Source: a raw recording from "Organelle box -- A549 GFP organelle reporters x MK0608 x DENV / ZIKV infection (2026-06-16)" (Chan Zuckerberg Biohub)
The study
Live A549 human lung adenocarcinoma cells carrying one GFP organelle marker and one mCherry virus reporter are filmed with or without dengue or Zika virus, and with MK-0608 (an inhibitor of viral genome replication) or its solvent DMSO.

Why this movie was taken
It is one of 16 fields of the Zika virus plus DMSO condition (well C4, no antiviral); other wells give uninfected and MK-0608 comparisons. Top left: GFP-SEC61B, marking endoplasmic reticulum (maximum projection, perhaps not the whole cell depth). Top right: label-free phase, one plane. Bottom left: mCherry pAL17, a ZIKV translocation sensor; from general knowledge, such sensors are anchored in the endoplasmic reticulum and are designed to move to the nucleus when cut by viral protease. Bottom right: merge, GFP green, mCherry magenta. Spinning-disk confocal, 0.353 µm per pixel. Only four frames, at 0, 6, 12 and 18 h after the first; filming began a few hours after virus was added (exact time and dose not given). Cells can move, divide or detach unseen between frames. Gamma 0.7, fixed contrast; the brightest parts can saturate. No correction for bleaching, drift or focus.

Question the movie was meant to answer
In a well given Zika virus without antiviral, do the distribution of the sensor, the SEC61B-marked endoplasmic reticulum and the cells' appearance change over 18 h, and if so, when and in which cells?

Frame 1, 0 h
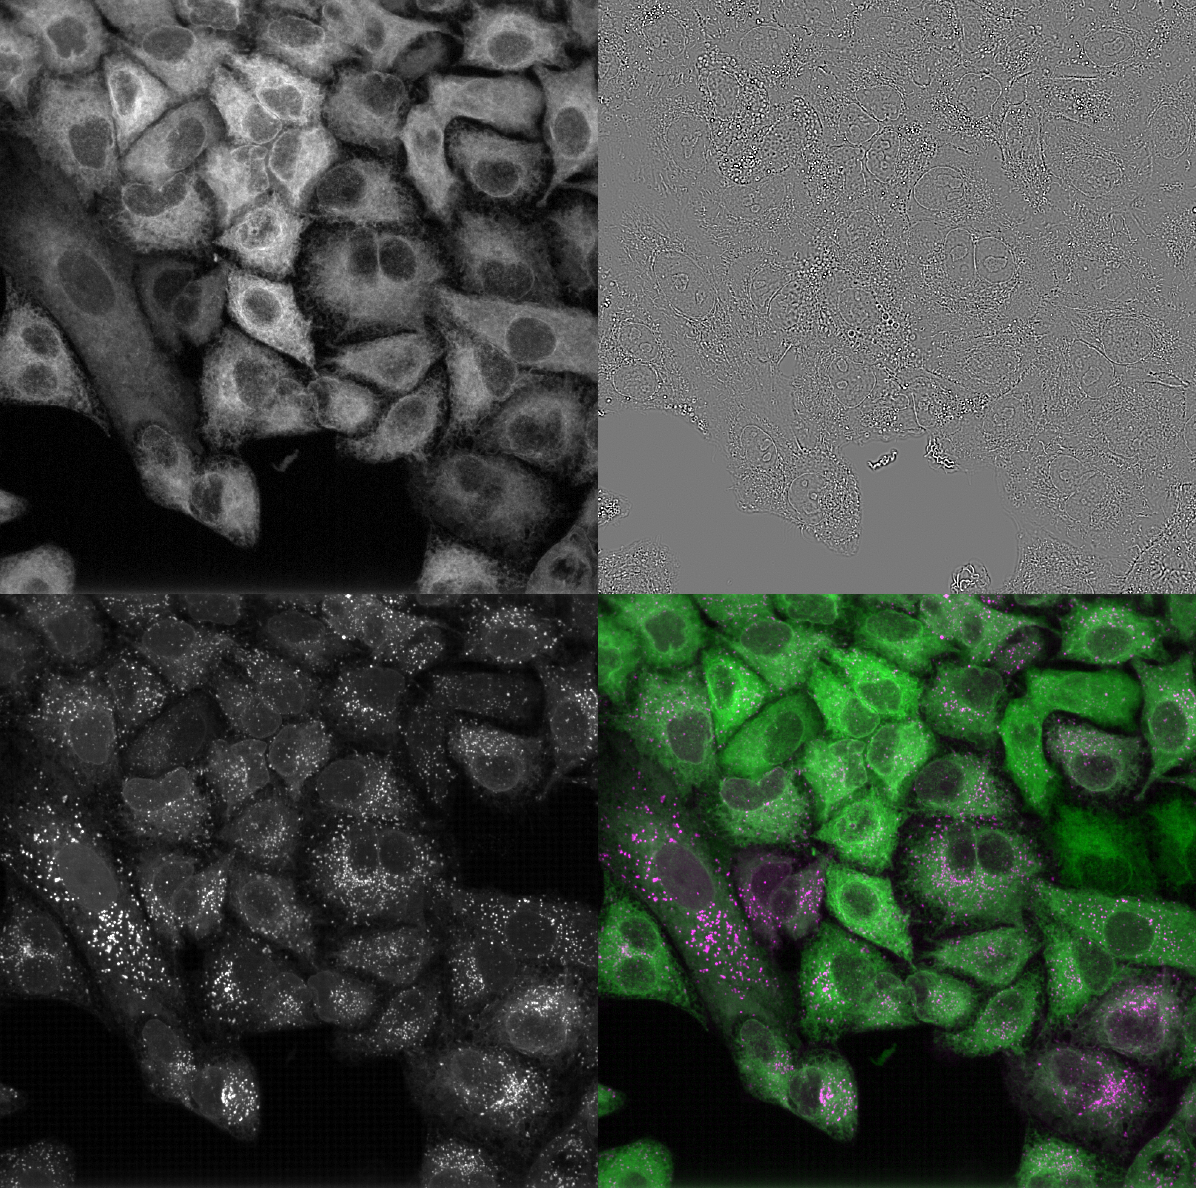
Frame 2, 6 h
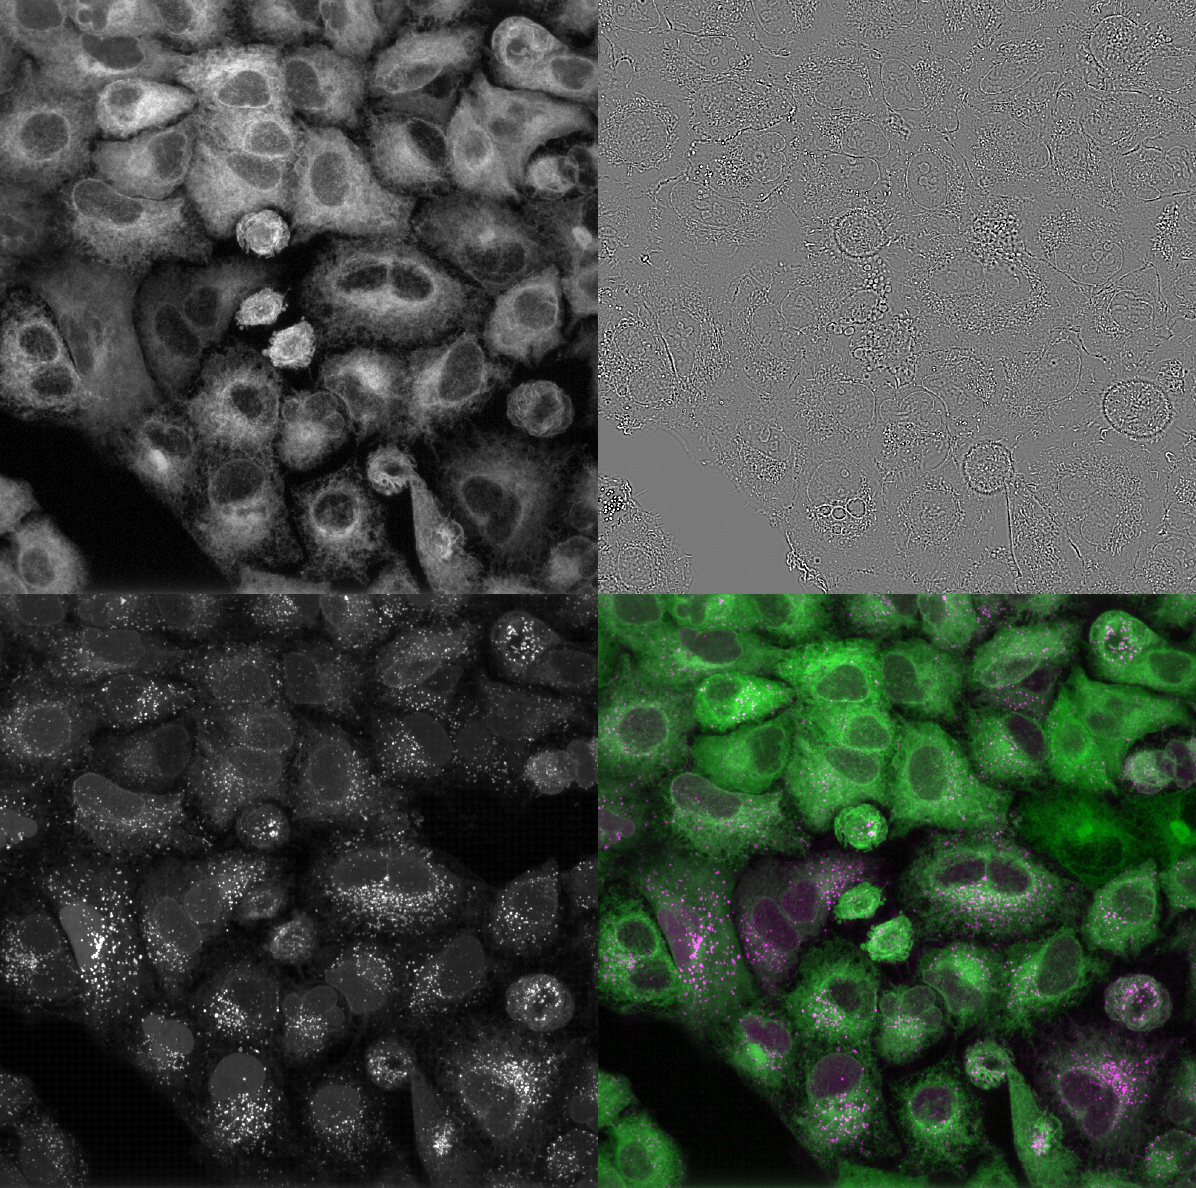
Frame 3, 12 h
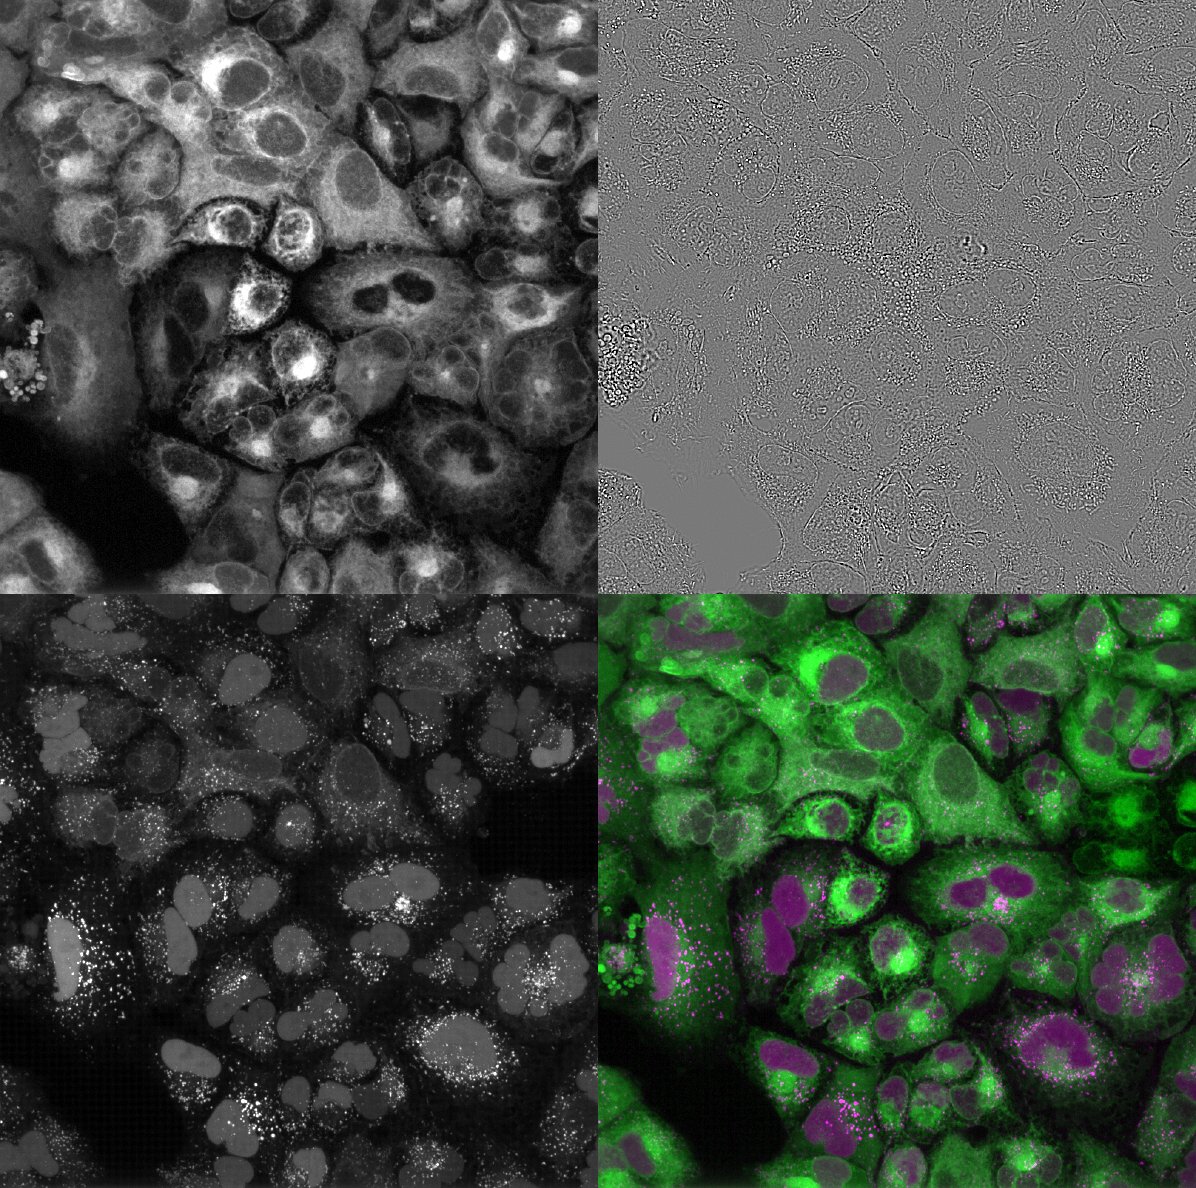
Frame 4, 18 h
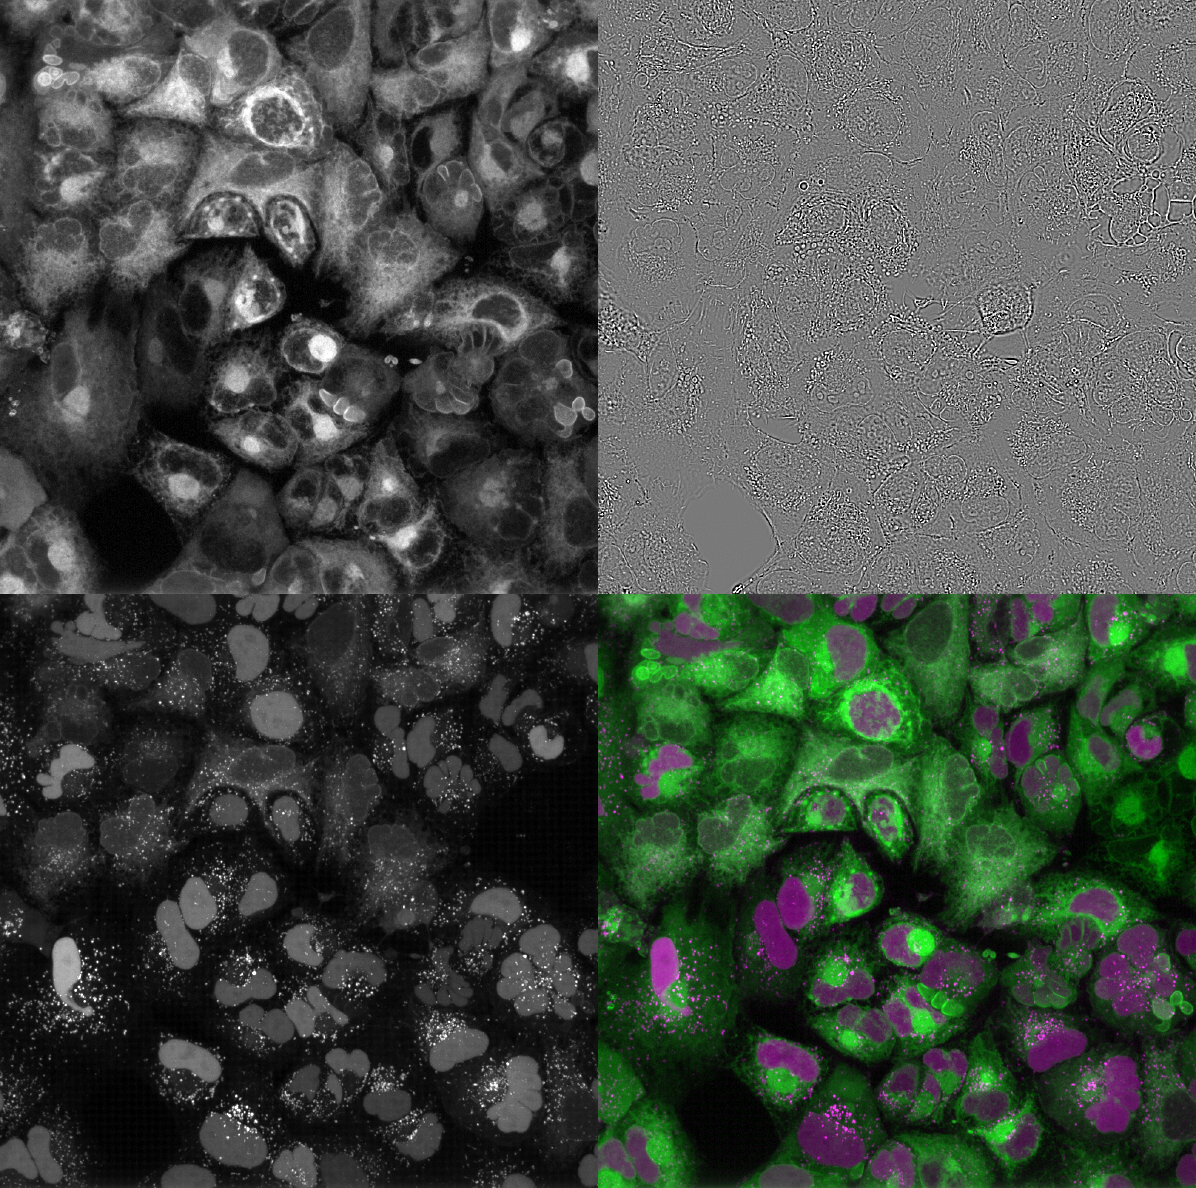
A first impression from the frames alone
Apparent sister pairs both have lobed nuclei, without sensor release or an ER mass. Seen: in two places, one cell with a smooth oval nucleus is replaced six hours later by two adjacent cells that both have lobed nuclei, low nuclear sensor and fine SEC61B-marked ER. An upper-central neighbour that seems not to have divided keeps a smooth, elongated nucleus. Inference: lobing may arise as the nucleus reassembles after mitosis, rather than from indentation by a viral ER mass. Causes could include early or sub-threshold infection disturbing spindles, a diffusible signal from infected neighbours, light damage, or baseline A549 mitotic error. The one-to-two replacement with both products lobed is more specific than the general note that lobed nuclei are common. The divisions themselves were not seen.

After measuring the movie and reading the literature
Lobed neighbouring nuclei also occur without virus
In a Zika-treated well, two cells are each replaced within six hours by two neighbours that both have lobed nuclei, but similar replacements occur in wells without virus, so Zika is not needed; whether cell division causes the lobing is unknown, because the divisions caught on film mostly gave smooth nuclei.

Tests this claim needs but the data cannot give come first: the divisions were not filmed, there is no DNA or spindle marker, and no per-cell virus stain. One test that could be run, following visibly dividing cells, came out against a general mitotic cause. Of 17 mitotic-looking cells, seven had scorable products: six gave two largely smooth nuclei, one gave one lobed and one smooth, none gave two lobed. These are eye scores.

The observation itself stands in 2 of 2 places. On the left, an oval nucleus at 6 h is replaced by two touching cells with scalloped nuclei at 12 h; in the upper centre, a smooth nucleus at 12 h is replaced by two cells with clefted or folded nuclei at 18 h. Hand outlines fall in solidity from 0.925 to 0.84-0.86 and from 0.97 to 0.91, but automatic outlines leaked and overlapped. The left mother was deeply notched at 0 h, before becoming oval. Nuclear sensor in the daughters, 0.084-0.100, is within the range of nine uninfected nuclei (0.059-0.115) and below released nuclei (0.148-0.325), although the left daughters exceed eight of those nine.

Is virus needed? Four candidate replacements occur in 2 of 3 uninfected movies. The closest is in A_4_0: a smooth nucleus at 6 h, then two cells with beaded nuclei at 12 h, solidity 0.95 to 0.71 and 0.68. The other three are weaker: one product may be two nuclei, one event shows no change in automatic solidity, and in B_4_4 the starting nucleus was already uneven. Lobed nuclei are also present in the first frames of all three uninfected movies. This meets the first reader's refutation condition in kind, not in frequency.

So the part of the interpretation naming baseline A549 behaviour is supported, infection-linked causes are not needed, and lobing during nuclear reassembly is undecided. Some nuclei also change between notched and smoother without dividing, so interphase reshaping in lobing-prone cells is nearly as likely.

Could the display make it? Maximum projection can overlay two nuclei or flatten folds, and may misread individual cases such as the two-piece nucleus in A_4_0. Clear focal clefts bounded by bright envelope, with scalloped edges in the sensor panel too, make this unlikely for the focal pairs. Six-hour sampling can create false sister pairs.

The nearest opened paper, PMC13761373, shows nuclear blebs typically forming within 12 h of mitotic exit in fibroblasts. The record has no paper. What remains is a practical caution, limited to these movies: lobed nuclei alone do not show infection.

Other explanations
1. Early or sub-threshold Zika infection as a needed cause (about 8%). For: Zika causes multipolar spindles in HeLa and CHME-5 (PMC5303270); left daughters' sensor exceeds 8 of 9 uninfected values. Against: four uninfected candidates; the left mother's sensor was already 0.109 at 0 h. A contribution to frequency is untested.

2. Diffusible signal from infected neighbours as a needed cause (about 3%). Against: uninfected wells. Contribution untested.

3. Viral ER mass indenting the nucleus (about 2% in the focal cells). Against: no mass in 4 of 4 daughters. Other cells not judged.

4. Interphase lobing, in cells prone to it, before or after division (about 40%). For: the left mother changes from notched to oval without dividing; visible mitoses rarely gave lobes (1 of 14 scored product nuclei). Against: smooth before, lobed in both products within one interval.

5. Unrelated cells moving in (about 15% per focal pair). For: 6 h gaps. Against: members of each pair match in brightness.

6. Light or reporter stress as a contributor (about 15%). Against light as the main cause: lobed nuclei already in the first frames. No unlabelled or unilluminated control.

Rivals 4-6 overlap with each other and with the baseline explanation, so these do not sum to 100%.

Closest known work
Nearest opened: PMC13761373 (by passage): in mouse fibroblasts nuclear blebs typically form within 12 h after mitotic exit. Same: abnormal nuclear shape after division without virus. Differs: blebs, not whole-nucleus lobes; tracked divisions; another cell type.

PMC5303270 (opened by passage): Zika gives supernumerary centriolar foci, and multipolar spindles in HeLa and CHME-5, not RPE-1. Differs: fixed cells, spindles rather than daughter shape; infection is not needed here.

PMC10754076 (opened by passage): flavivirus concentrates ER in perinuclear compartments; relevant to the ER-mass rival only. PMC9640912 (opened, word search, no match). PMC11602486 (opened by passage): chromosome alignment needed for proper daughter nuclei; no lobing passage found. PMC2851613 (abstract only): post-mitotic micronuclei and buds, the latter also in interphase, in HeLa under replication stress. PMC5180086 (abstract only).

Left as new: only that matched lobed neighbours also appear in uninfected A549 reporter cells, a descriptive case.

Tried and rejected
Watershed outlines leaked and did not separate smooth from lobed. Fold profiles depend on where the line crosses. Hand traces are few and unblinded. Phase did not resolve divisions. My earlier reading that nuclei of this line often reform lobed after mitosis was tested by following visible mitotic-looking cells and is withdrawn as a general statement: 0 of 7 scorable gave two lobed nuclei. Rates per condition were not attempted because of 6 h gaps and crowding. Searches for lobed A549 sister nuclei gave no direct match.

